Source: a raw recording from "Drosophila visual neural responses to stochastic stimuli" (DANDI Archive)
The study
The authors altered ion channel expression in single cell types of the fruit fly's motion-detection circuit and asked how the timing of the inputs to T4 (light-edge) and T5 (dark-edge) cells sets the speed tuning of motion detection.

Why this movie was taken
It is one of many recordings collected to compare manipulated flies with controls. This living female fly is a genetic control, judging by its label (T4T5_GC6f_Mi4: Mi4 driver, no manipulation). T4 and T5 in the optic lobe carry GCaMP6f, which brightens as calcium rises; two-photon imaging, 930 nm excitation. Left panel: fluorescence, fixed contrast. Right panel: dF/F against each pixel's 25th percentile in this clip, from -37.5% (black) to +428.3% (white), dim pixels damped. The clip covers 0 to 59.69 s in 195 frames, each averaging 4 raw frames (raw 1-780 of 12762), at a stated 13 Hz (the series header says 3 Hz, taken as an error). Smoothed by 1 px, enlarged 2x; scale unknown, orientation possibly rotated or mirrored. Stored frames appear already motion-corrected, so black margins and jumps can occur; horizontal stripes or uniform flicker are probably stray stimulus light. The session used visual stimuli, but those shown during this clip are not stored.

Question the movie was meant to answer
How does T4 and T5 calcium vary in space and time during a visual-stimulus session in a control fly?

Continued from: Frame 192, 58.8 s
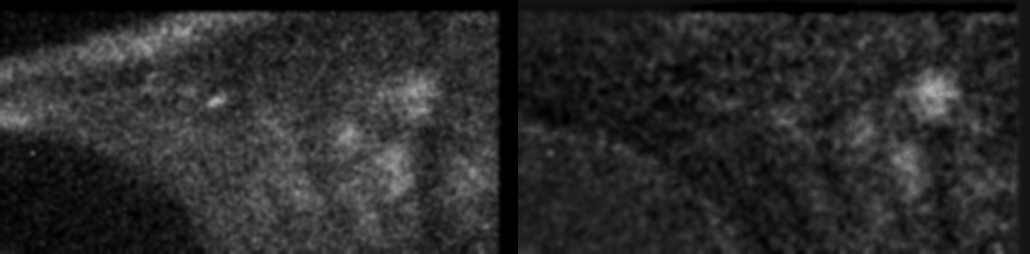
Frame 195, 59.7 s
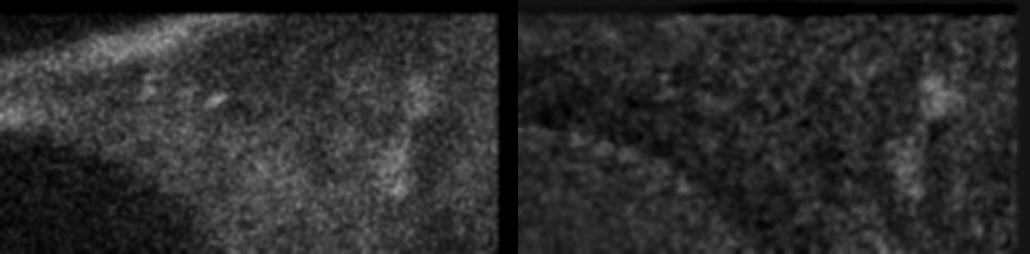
T4/T5 calcium peaks in two deep groups of terminals near 59.1 s, then falls as the clip ends. The compact patch and the elongated group beside it brighten and sharpen together in raw fluorescence and dF/F, while the third group, nearer the bordering strip, and the diffuse far-margin rise fade. By 59.4 s both remaining groups have lost much of their signal, and they change little by 59.7 s. A fast drop followed by a weak residue fits loss of drive, then calcium clearance and GCaMP6f unbinding, though slight refocusing may have sharpened the peak.

Both groups fade in place, without the sweep seen near 12–14 and 33–35 s. Their layout closely resembles the hot spots of 9.5–10.9 s, which also appeared early in a brightening, so the display may have begun repeating its first light edge after about 49 s. The unlabelled region is still brightening as these groups dim, so stray light doesn't account for the local response and the edge is probably still crossing. The rim along its border at 59.7 s is sample shift. The clip ends before the response to this edge is complete.

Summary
T4 and T5 cells compare inputs of different timing from neighbouring points in space and, in other work, send direction-specific signals to four lobula plate layers. Here GCaMP6f fills what are probably the lobula plate terminals and two dendritic strips: T4 dendrites in medulla layer 10 (the bordering strip) and T5 dendrites in lobula layer 1 (beside the unlabelled region). The population fired in five bouts, about 9.2–15.7, 21.8–26.5, 32.9–38, 45.2–49 and from 58 s to the end, and each coincided with a gradual change in stray screen light. Light rose during bouts one, three and five and fell during two and four; the cells rested under both steady bright and steady dark screens. The bordering strip responded strongly only in the first and third bouts, both brightenings, and the lobula-side strip mainly during dimming. In the lobula plate, activity swept from the far corner inward at 11.7–14.2 and 24.0–25.8 s, and back toward the corner at 32.9–35.4 and 45.2–47.4 s. Light and dark edges crossing the screen, first in one direction and then in reverse, are the simplest explanation. Most groups faded within about a second. Focus and sample shifts confuse some weaker signals.

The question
The movie answers this fairly well. T4/T5 calcium in this control is sparse in time and patchy in space: quiet at 0.0 and 26.8 s, a saturating patch at 12.9 s beside neuropil near baseline, a different structure (the bordering strip) at 35.4 s, and two fading deep groups at 59.7 s. Its timing follows changes in screen brightness, and three other control recordings show the same bright and dark schedule. Stray light suggests edge polarity, and the strips help separate T4 from T5, but neither the true direction on screen nor the speed is recorded. Other T4/T5 sessions have begun with light and dark edges in several directions to identify cells (PMC13211874), which would fit. Speed tuning, and any effect of manipulating Mi4, cannot be judged from one control clip.

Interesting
1. The bordering strip reached about 180% above its control level in the first and third bouts, both brightenings, but only 20–40% during dimming; the lobula-side strip showed the opposite preference. This matches T4 dendrites in the medulla and T5 dendrites in the lobula. Confidence is fairly high in the difference and moderate in the anatomy. A neuropil counterstain, or separate T4 and T5 drivers with recorded edges, would test it.

2. Lobula plate sweeps reversed between the first pair of bouts and the second, and two adjacent bands swapped dominance with them for both polarities. They may be neighbouring layers tuned to opposite directions. Confidence is high in the reversal and moderate in the layers. Aligning responses to recorded edge directions and mapping preferred direction across the bands would test it. The T4 strip did not clearly reverse, running toward the narrow end both times, which remains unexplained.

3. After both dark edges, the lobula-side strip stayed raised for several seconds in darkness. T5 dendrites may receive sustained dark-driven input, or calcium may clear slowly there; small shifts along that border are an alternative. Confidence is low. Imaging with a calcium-insensitive red marker, and dark periods of different lengths, would separate these.

